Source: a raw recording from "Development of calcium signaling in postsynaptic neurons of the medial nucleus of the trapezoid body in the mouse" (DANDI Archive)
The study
MNTB neurons are glycinergic auditory brainstem relay cells, each driven by a giant glutamatergic synapse, the calyx of Held. The authors imaged calcium in slices from mice aged one day to three weeks, spanning hearing onset (about day 12), while giving transmitter receptor agonists or trains of electrical stimuli.

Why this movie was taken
It is one of many recordings made to compare receptor-linked calcium signals across ages. Here NMDA, agonist of NMDA-type glutamate receptors, was applied to a slice from a postnatal day 21 mouse (sex not recorded). Widefield GCaMP fluorescence brightens as calcium rises. Left: fluorescence at fixed contrast, not corrected for bleaching. Right: dF/F against each pixel's first 40 s, with a rough regional bleaching correction that may distort slow changes; black -1.7%, dark grey none, white +5.0%, a narrow range. Background is not subtracted and motion is not corrected: paired light and dark edges suggest movement, slowly darkening cells may be bleaching, and bands or uniform shifts may be optical. 199 frames, about 3 s apart, 0 to 595 s; pixels binned 4x4. Scale, drug dose and application time are not stored; the recording may be uneventful.

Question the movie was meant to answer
Does calcium in MNTB cells change when NMDA is applied at this age, and if so when and in which cells?

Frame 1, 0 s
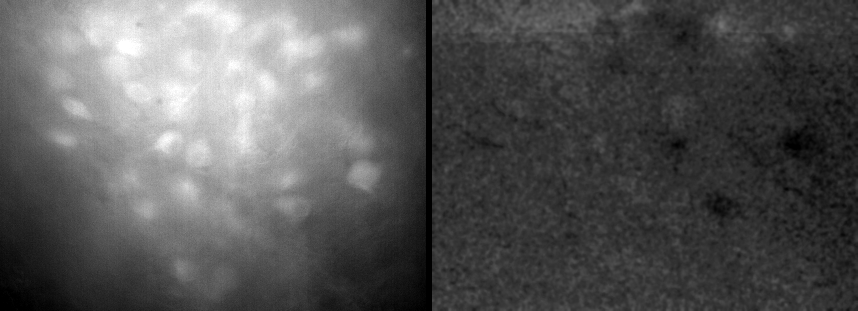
The slice holds principal neurons of the MNTB, compact glycinergic cells that turn excitation from the opposite ear into precisely timed inhibition. Each is normally fired by one calyx of Held, whose glutamate acts mainly through fast AMPA receptors. NMDA receptors add a slower, calcium-permeable current. Reports differ on its fate after hearing onset: one cited study found a developmental decrease in the receptors, another found that the current persists and speeds up (both cited in PMC5541344), so the response at day 21 is hard to predict. Bath NMDA acts without glutamate release from the calyx. Calcium could enter through the receptors, once depolarization relieves their magnesium block, and through voltage-gated channels, before buffers, pumps and exchangers bring it down.

The neurons now appear to be near rest. Several dozen rounded somata carry GCaMP at differing brightness, which could reflect expression, depth or resting calcium. One cell has a bright crescent beside a dimmer region, probably cytoplasm around an eccentric, GCaMP-poor nucleus, and a few cells show short stubs of process. Diffuse glow between somata likely mixes neuropil with out-of-focus cells.

dF/F is nearly flat, with no coordinated rise. A few soma-sized spots lie below their own 40 s average, so those cells may gain calcium slightly within the baseline, though small tissue movement could also do this.

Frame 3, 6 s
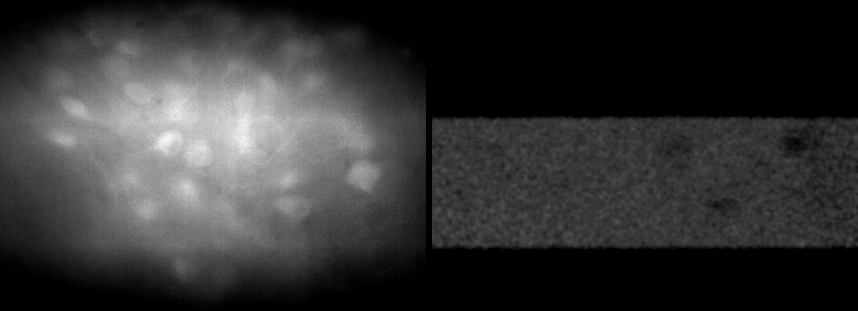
The MNTB neurons show no sign of an NMDA response yet. The abrupt fall in fluorescence at 6 s is almost certainly a loss of excitation light, because somata, neuropil and background darken together along straight boundaries that ignore cell borders. A fall in calcium would follow individual cells. Calcium in the shaded neurons cannot be judged here.

In the band that is still lit, the cells keep their shape and position, and the crescent-bearing soma and its round neighbour show no dF/F change. The few low spots persist, fainter than at 0 s. Two match dim somata, one beside the large bright cell and one below it, and the third lies over a blurred, elongated bright structure. They are drifting up toward their own baseline average. A small recovery of resting calcium could do this, but so could slight settling of the slice or focus. Because only isolated spots change, while a bath agonist would reach many cells, the drift is probably not driven by NMDA.

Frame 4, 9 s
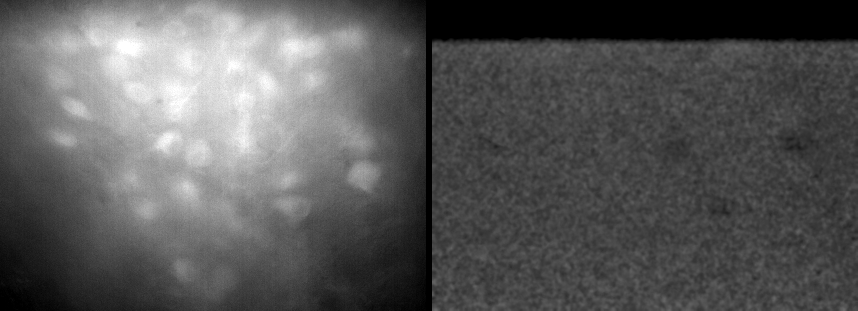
The MNTB neurons are still at their baseline calcium, with no NMDA response. Illumination has returned to most of the field, and the cells that were shaded reappear in both the upper and lower nucleus with their rounded outlines intact. Their dF/F is flat, so their brightening in the raw image is returning light rather than calcium entry. This supports the earlier reading of the dark interval as lost excitation. Only the uppermost strip of tissue is still too poorly lit to judge.

The three low spots have faded further toward their own average, most clearly in the dim soma beside the large bright cell. That gradual approach, confined to a few places, fits a small recovery of resting calcium or slow settling of the slice, and these frames cannot separate the two. The crescent-bearing soma and its round neighbour stay unchanged, so nothing yet suggests that agonist is acting across the nucleus.

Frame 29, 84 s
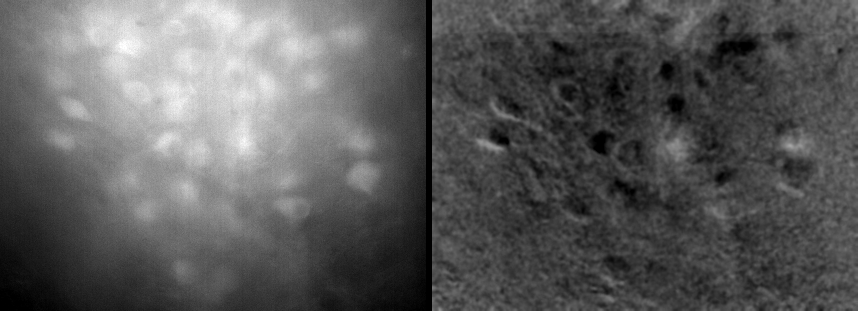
The MNTB neurons still show no nucleus-wide calcium rise that could be assigned to NMDA. Instead, from about 33 s they diverge gradually: a few places brighten while many somata dim, including the crescent-bearing cell and several in the upper nucleus.

The brightening is strongest in the blurred elongated structure and the dim soma beside the large bright cell, two of the original low spots. Both cross their baseline without a sudden onset, and the elongated structure tightens into a compact bright spot. Meanwhile the crescent loses definition, and paired light and dark edges or rings form around other somata. Together these changes favour slow movement of the tissue through focus, so the calcium-recovery explanation I offered earlier now looks less likely. Bleaching probably adds to the dimming, and slight cell swelling is possible but not shown. A small calcium rise in the two brightening sites cannot be excluded. The shading at 60 s is another loss of light, with the same local pattern persisting in the lit band.

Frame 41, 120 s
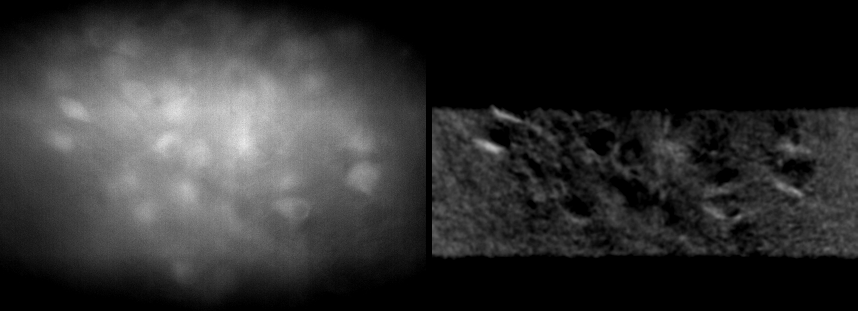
The MNTB neurons still show no calcium rise that could be assigned to NMDA; most drift further below baseline. The dimming deepens in steps: at 93 and 105 s cells, neuropil and the nucleus's margins fall together and recover only partly, so falling lamp output adds to any bleaching. Because background is not subtracted, such a loss weighs most on the bright upper nucleus. Several somata also lose contrast against their own surroundings, which lamp output alone explains poorly; bleaching, movement through focus or a slow fall in resting calcium could all do this.

The dim soma beside the large bright cell loses about half of its earlier brightening, and the elongated structure weakens, so neither site shows a growing response. The large bright cell and other widely separated somata brighten along the same side while their bodies darken, as expected if the tissue is shifting together. The crescent-bearing soma keeps losing contrast but remains recognisable. Light drops out over the uppermost tissue at 108 s and over the upper and lower nucleus at 120 s, leaving both unreadable now.

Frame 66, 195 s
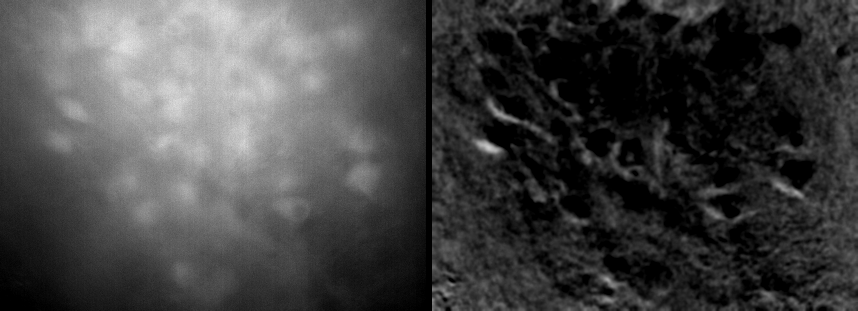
The MNTB neurons show no calcium rise that could be assigned to NMDA through 195 s. Light over the upper nucleus comes and goes, but whenever it returns the somata there are below baseline too and slowly darken. The field-wide drops at 132 and 186 s take in cells and background together and recover only partly, so they are probably lamp fluctuations. Between 150 and 195 s the somata gain nothing on the tissue around them, although neurons in several other recordings of this study given NMDA begin to brighten near then.

Many somata are now darker than the tissue around them. Bleaching could produce this, because GCaMP supplies more of the light over a soma than over surrounding tissue, where unsubtracted background dilutes the loss. A slow fall in resting calcium remains possible.

The large bright cell, the crescent-bearing soma and cells across the nucleus from them keep bright lower edges against dark bodies, fitting a small common displacement that is still growing. The dim soma beside the large bright cell begins to show a rim around a darker round centre, probably its nucleus coming into focus, while the elongated structure dwindles to a faint streak. Both weaken the case for an early calcium response at those sites. NMDA may not have reached the cells yet, or their receptor-driven calcium entry may be too small to detect.

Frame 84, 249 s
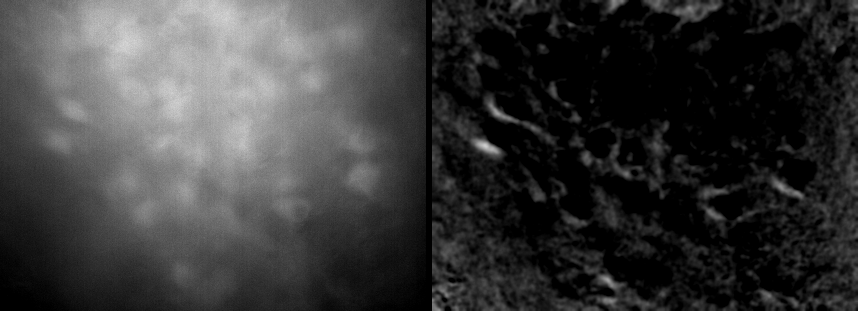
The MNTB neurons still show no calcium rise that could be assigned to NMDA; nearly all the somata and much of the tissue between them have sunk further below baseline. The descent is uneven: the whole field dips sharply at 201 s and less at 213 s, recovers partly each time, then darkens slowly to 249 s. Cells and neuropil rise and fall together, so these steps probably reflect lamp output rather than synchronized calcium changes. The underlying decline fits continued bleaching, although a slow fall in resting calcium is not excluded. Much of the upper nucleus is now at the black limit, so small differences between cells there are hidden.

The large bright cell scarcely moves in this interval, but the paired cells across the nucleus and the crescent-bearing soma continue to creep, so the tissue is deforming unevenly rather than settling. No soma brightens as a whole, as receptor-driven calcium entry would be expected to produce. The light loss at 240 s is brief, and the same pattern returns afterwards.

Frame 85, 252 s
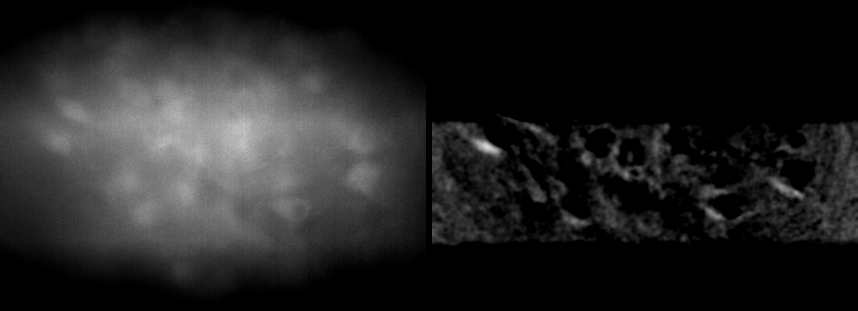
The MNTB neurons show no calcium rise that could be assigned to NMDA in this 3 s step. Excitation light is lost again: somata, neuropil and background in the upper and lower nucleus darken together, which says nothing about their calcium.

In the band that is still lit, the large bright cell and the crescent-bearing soma keep dark bodies with bright lower edges, and the bright streak beside the paired cells across the nucleus persists, so the tissue has not visibly moved further. The tissue between somata is slightly less dark than at 249 s, making several round cell bodies in the middle of the nucleus stand out as dark discs. That small lift is shared across the band, so it probably reflects illumination rather than calcium entering neuropil. The somata themselves remain below baseline, as bleaching would predict, although a slow fall in resting calcium is still not excluded.

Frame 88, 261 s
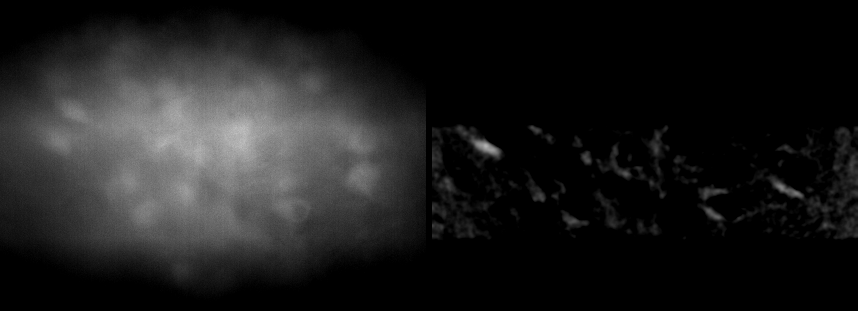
The MNTB neurons still give no calcium response that could be assigned to NMDA. Within the lit band, cells and neuropil darken at 255 s, partly recover at 258 s and darken again by 261 s. Rising and falling together on a 3 s step, and doing so twice, is most simply explained by unstable illumination. It also supports reading the lift between somata at 252 s as light rather than calcium entering neuropil. The upper and lower nucleus stay too poorly lit to judge.

The large bright cell and the crescent-bearing soma keep their bright lower edges through these swings, so the tissue has probably not shifted further. No soma brightens as a whole in the raw fluorescence. However, most cell bodies now sit at the black limit of the dF/F display, so a small calcium rise starting from this lowered level could be hidden. A large response across the lit cells is unlikely, but a weak one, plausible at this age, cannot be excluded.

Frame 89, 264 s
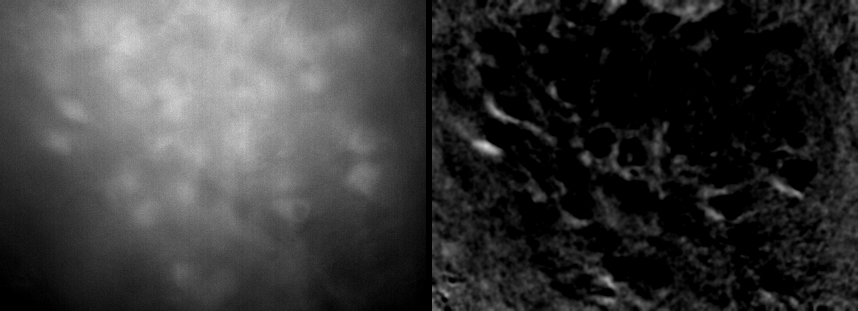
The MNTB neurons still show no calcium rise that could be assigned to NMDA, and this now holds again for the upper and lower nucleus. Light has returned there, and the upper somata reappear in raw fluorescence in their earlier places, yet their dF/F remains at or near the black limit. Their reappearance is therefore restored excitation, and no large, lasting calcium rise had built up in them while they were shaded. A brief or weak one could have been missed.

The deepest loss lies over the soma-rich core, while the nucleus's margins stay closer to baseline. In mid-nucleus, two somata stand out as dark discs ringed by tissue only slightly lighter than themselves. This fits bleaching where GCaMP is concentrated, although lower resting calcium would look similar, and weaker excitation would also darken the bright core most because background is not subtracted. The large bright cell, the crescent-bearing soma and the paired cells across the nucleus keep one-sided bright edges, as a small displacement predicts.

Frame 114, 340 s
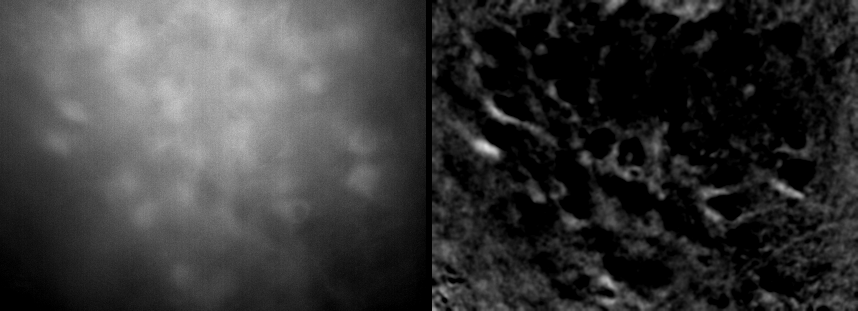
The MNTB neurons show no calcium rise that could be assigned to NMDA through 340 s. Their slide below baseline appears to level off in dF/F, but raw fluorescence of cells and the tissue between them keeps falling, so the levelling belongs to the bleaching correction rather than to calcium. Apart from brief light disturbances, a field-wide dip at 301 s and shading of the uppermost tissue at 316 s, the pattern changes little. Cells and neuropil dim together at 301 s and recover most of the loss, as expected from lamp output.

By 340 s the tissue between the upper somata is slightly lighter in dF/F, so several cell bodies there separate as dark discs. Because that tissue is still fading in raw light, this is not calcium entering neuropil.

The large bright cell, the crescent-bearing soma and the paired cells across the nucleus have all moved a little further since 264 s, and the crescent is blurring into its surroundings. The slice is therefore still shifting, probably through focus as well as sideways, which adds to the loss of somatic signal. A weak response could still lie below the display's black limit.

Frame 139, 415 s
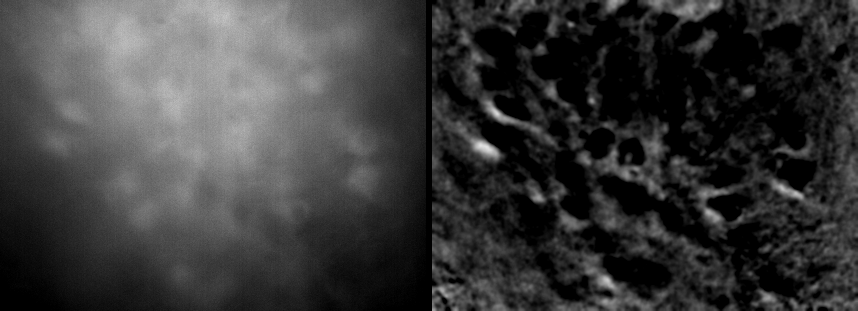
The MNTB neurons still show no calcium rise that could be assigned to NMDA. What changes in dF/F is the tissue between them: after a field-wide dip that is deepest at 361 s it recovers by 379 s, is lighter by 391 s and stays so to 415 s, most clearly in the upper nucleus, where more somata now separate as dark discs. In raw fluorescence this same tissue keeps fading, so the lift comes from the bleaching correction and gives no support for a calcium rise in dendrites or glia.

The somata stay at the black limit, and in raw fluorescence the crescent-bearing cell and the paired cells across the nucleus fade further against their surroundings. Continued bleaching of somatic GCaMP or slowly falling resting calcium could do this. So could the slice moving through focus, because the crescent blurs away while the once-diffuse soma beside the large bright cell shows an increasingly distinct rim around a dark centre. The one-sided bright edges broaden as the cells creep onward, which is displacement of the tissue rather than swelling.

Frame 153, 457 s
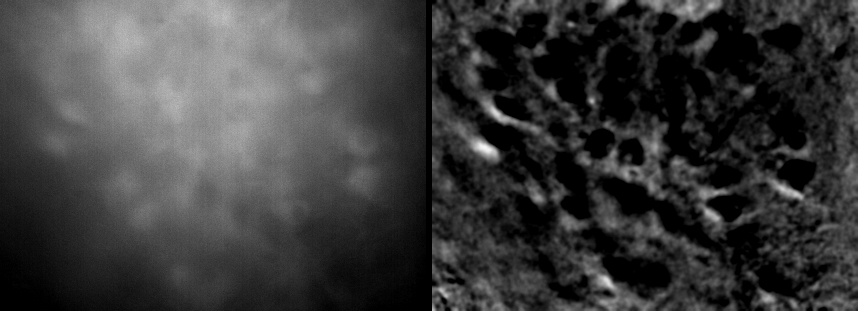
The MNTB neurons still show no calcium rise that could be assigned to NMDA, and their state barely changes from 415 to 457 s. Cells, neuropil and the nucleus's margins dim together at 433 s and recover most of the loss by 442 s, as lamp fluctuation would predict. The brief loss at 442 s affects only the uppermost strip of tissue and is again a shading of the light.

By 457 s the tissue between the upper somata is a little lighter in dF/F, so more cell bodies separate as dark discs. No cell or process leads this, and raw fluorescence of the same tissue still falls, so it reflects the bleaching correction rather than calcium entering dendrites or glia.

The paired cells across the nucleus keep their outlines and one-sided bright edges while continuing to creep slowly, so tissue movement rather than cell swelling, which sustained NMDA receptor activation can cause in other neurons, accounts for the edges. The somata remain at the black limit, and raw fluorescence shows none brightening, so only a weak response could be hidden.

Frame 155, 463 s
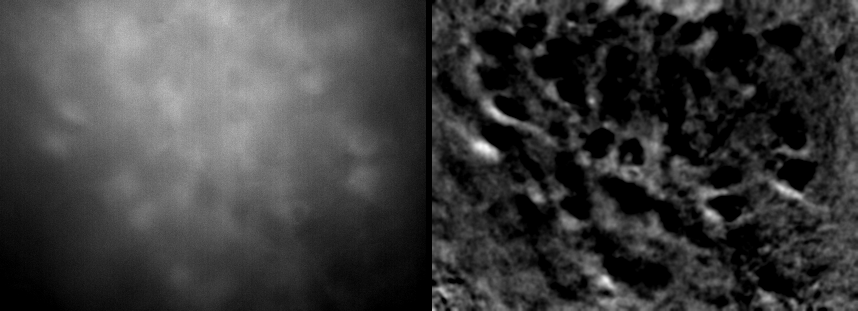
The MNTB neurons still show no calcium rise that could be assigned to NMDA, and their state is essentially unchanged from 457 to 463 s. The upper and lower nucleus lose excitation light at 460 s. When it returns 3 s later, their somata reappear in the same places and are still at or near the black limit, so no large, lasting calcium rise developed while they were shaded.

The somata in the middle of the nucleus stay lit throughout and keep their dark bodies, with no whole-cell brightening. The crescent-bearing cell and the paired cells across the nucleus also keep their one-sided bright edges, so there is no sign of swelling or fresh displacement. This stability fits bleached GCaMP over cells near resting calcium, although a stable, lower resting level would look the same, and a weak response could still be hidden.

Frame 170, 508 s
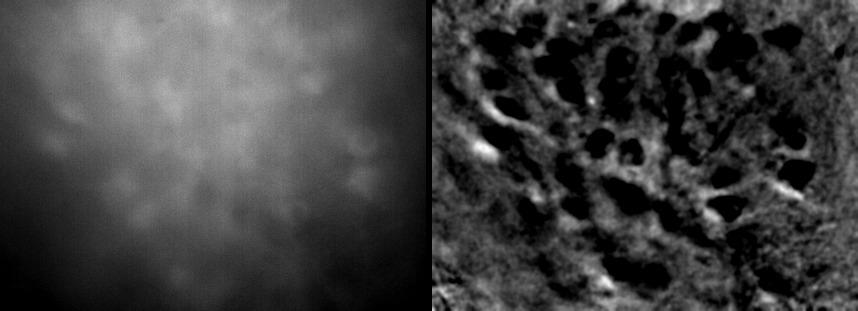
The MNTB neurons still show no calcium rise that could be assigned to NMDA. Cells, neuropil and the nucleus's margins darken together at 487 s and are largely back by 493 s, so this dip is most simply another lamp fluctuation.

By 508 s the tissue between the upper somata is slightly lighter in dF/F than at 463 s, and dark patches that had merged there resolve further into separate cell bodies. The lift is gradual, shared across the tissue and led by no cell or process, and raw fluorescence of the same tissue continues to fall. A regional bleaching correction produces this by overcompensating neuropil while undercompensating GCaMP-rich somata, so it is not evidence of calcium rising in dendrites or glia.

The paired cells across the nucleus keep their outlines through the dip, while their one-sided bright edges widen slightly as the tissue continues to drift; nothing suggests swelling. No soma brightens as a whole in raw fluorescence, but the black limit could still hide a weak somatic response.

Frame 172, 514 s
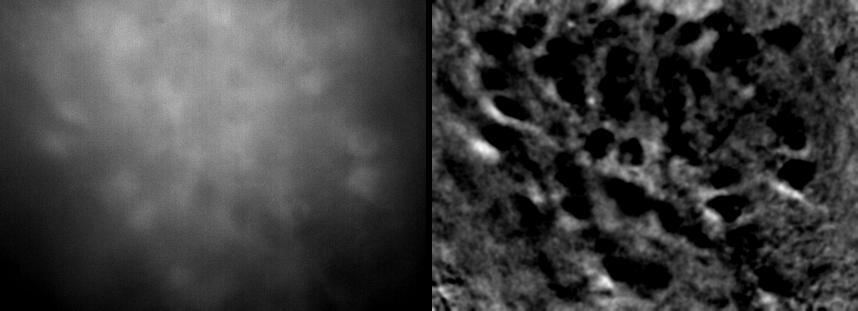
The MNTB neurons still show no calcium rise that could be assigned to NMDA, and their state is essentially unchanged from 508 to 514 s. The upper and lower nucleus lose excitation light at 511 s. When it returns 3 s later, their somata reappear in the same places as the same dark discs, so no large, lasting calcium rise developed out of view.

Mid-nucleus somata that stayed lit remain at the black limit, and the paired cells across the nucleus keep their one-sided bright edges, so no swelling or new displacement is evident. The tissue between somata does not lighten further and is, if anything, marginally darker in places, a difference no larger than the usual lamp flicker. Neuropil therefore adds no support for a growing calcium signal in dendrites or glia. Bleached GCaMP in cells near resting calcium remains the simplest reading, though a weak somatic response could still be hidden.

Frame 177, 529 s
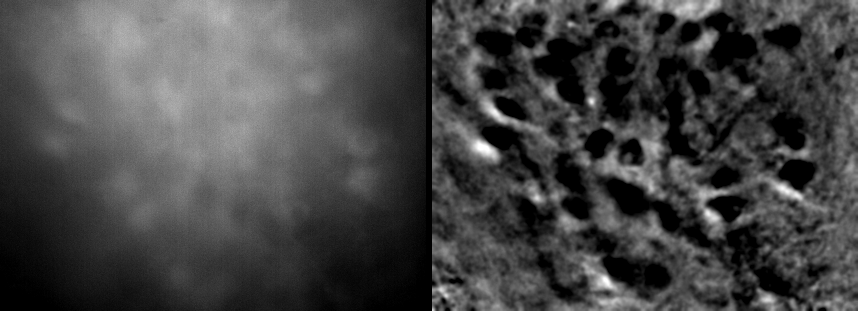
The MNTB neurons still show no calcium rise that could be assigned to NMDA. From 514 to 529 s the tissue between them lightens slightly in dF/F, and dark patches that had merged in the upper and lower nucleus resolve into separate cell bodies. No cell or process leads the lift, and raw fluorescence of the same tissue does not rise with it, so the bleaching correction explains it better than calcium entering dendrites or glia.

Between the elongated structure and the dim soma beside the large bright cell, a thin dark oblique line persists, possibly a process losing fluorescence like the somata, or a displaced edge. Faint rounded, soma-sized patches nearby stay closer to baseline than the dark discs; they may be cells with little GCaMP or lying out of focus, and they do not flare. The paired cells across the nucleus keep their outlines and bright edges, with no sign of swelling and too little movement to see in 15 s. A weak somatic response below the black limit could still be hidden.

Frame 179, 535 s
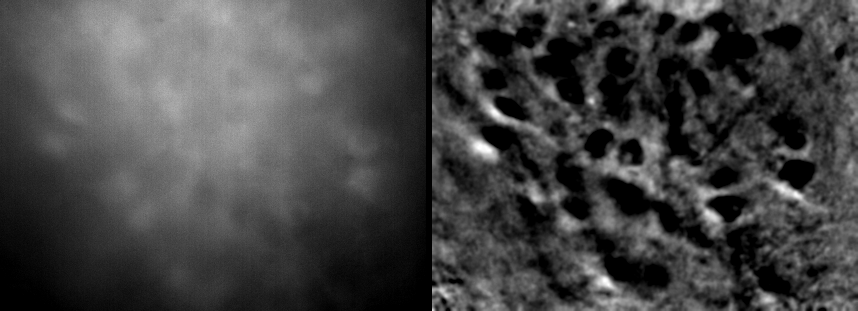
The MNTB neurons still show no calcium rise that could be assigned to NMDA, and their state is essentially unchanged from 529 to 535 s. The upper and lower nucleus lose excitation light at 532 s. When it returns 3 s later, their somata reappear as the same dark discs in the same places, so no large, lasting response developed while they were shaded.

In the middle of the nucleus, one soma that stays lit, the round neighbour of the crescent-bearing cell, keeps a paler patch inside a dark rim throughout. The patch could mark a GCaMP-poor nucleus, but raw fluorescence of this soma gave no distinct dim nucleus there at the start, so a shift of the cell through focus or sideways explains it at least as well. Because the patch does not grow or flare, it is not evidence of calcium entry.

The paired cells across the nucleus keep their outlines and bright edges, giving no sign of swelling or visible movement in this short step. A weak somatic response could still be hidden below the black limit.

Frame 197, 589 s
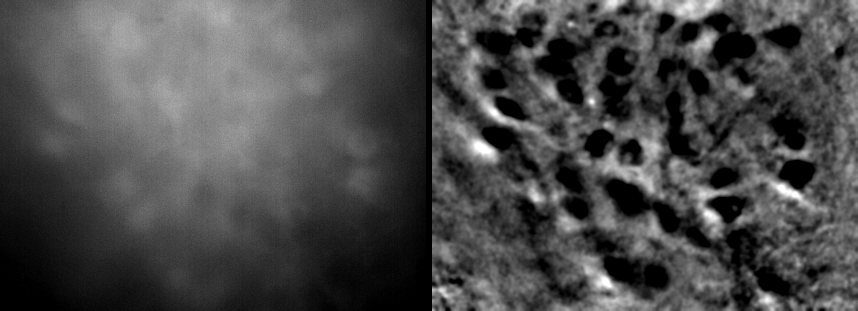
The MNTB neurons still show no calcium rise that could be assigned to NMDA, now almost at the end of the recording. From 535 to 589 s the tissue between them lightens slowly in dF/F, and merged dark patches in the upper nucleus separate further into single somata. The oblique line near the dim soma beside the large bright cell grows fainter along with this shared lift. Raw fluorescence of the same tissue still falls, so the lift is error in the bleaching correction rather than calcium entering dendrites or glia.

The somata stay at the black limit, and none brightens as a whole in raw fluorescence. The paired cells, the large bright cell and the soma beside the oblique line continue to creep, so their one-sided bright edges broaden; this is movement, and it gives no sign of swelling.

A large, sustained response across the nucleus is therefore unlikely. Small receptor currents at this age could explain that, but reports disagree on whether NMDA receptor currents decline after hearing onset or persist with faster kinetics (PMC5541344, PMC4929335). Magnesium block, a low dose or poor drug delivery could give the same result, and bleaching could hide a weak response.

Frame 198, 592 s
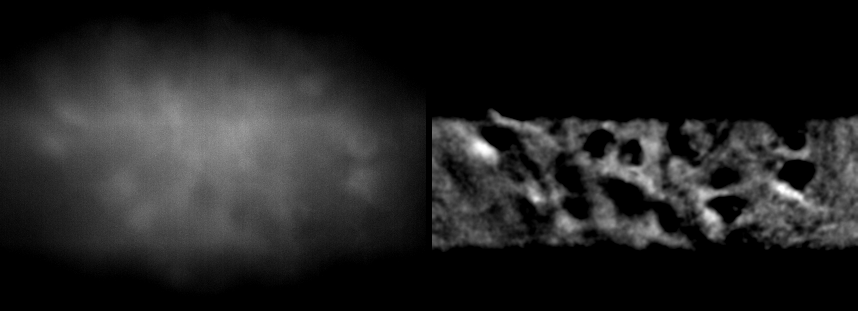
The MNTB neurons show no calcium rise that could be assigned to NMDA in this 3 s step. Excitation light is lost again over the upper and lower nucleus, where somata, neuropil and background fade together, so calcium there cannot be judged at this moment.

In the middle of the nucleus, the somata that stay lit remain dark discs at the black limit. The round neighbour of the crescent-bearing cell still has its paler centre inside a dark rim, unchanged, so neither part shows calcium entry. The paired cells and the somata across from them keep their one-sided bright edges, giving no evidence of swelling or of movement within this step. Neuropil between the lit cells shows no local flare. Some somata near the border of the shaded tissue merge into it, but this follows the falling light rather than the cells.

Bleached GCaMP over cells near resting calcium, seen through slowly shifting focus, remains the simplest reading, although lower resting calcium would look similar and a weak response could still be hidden.

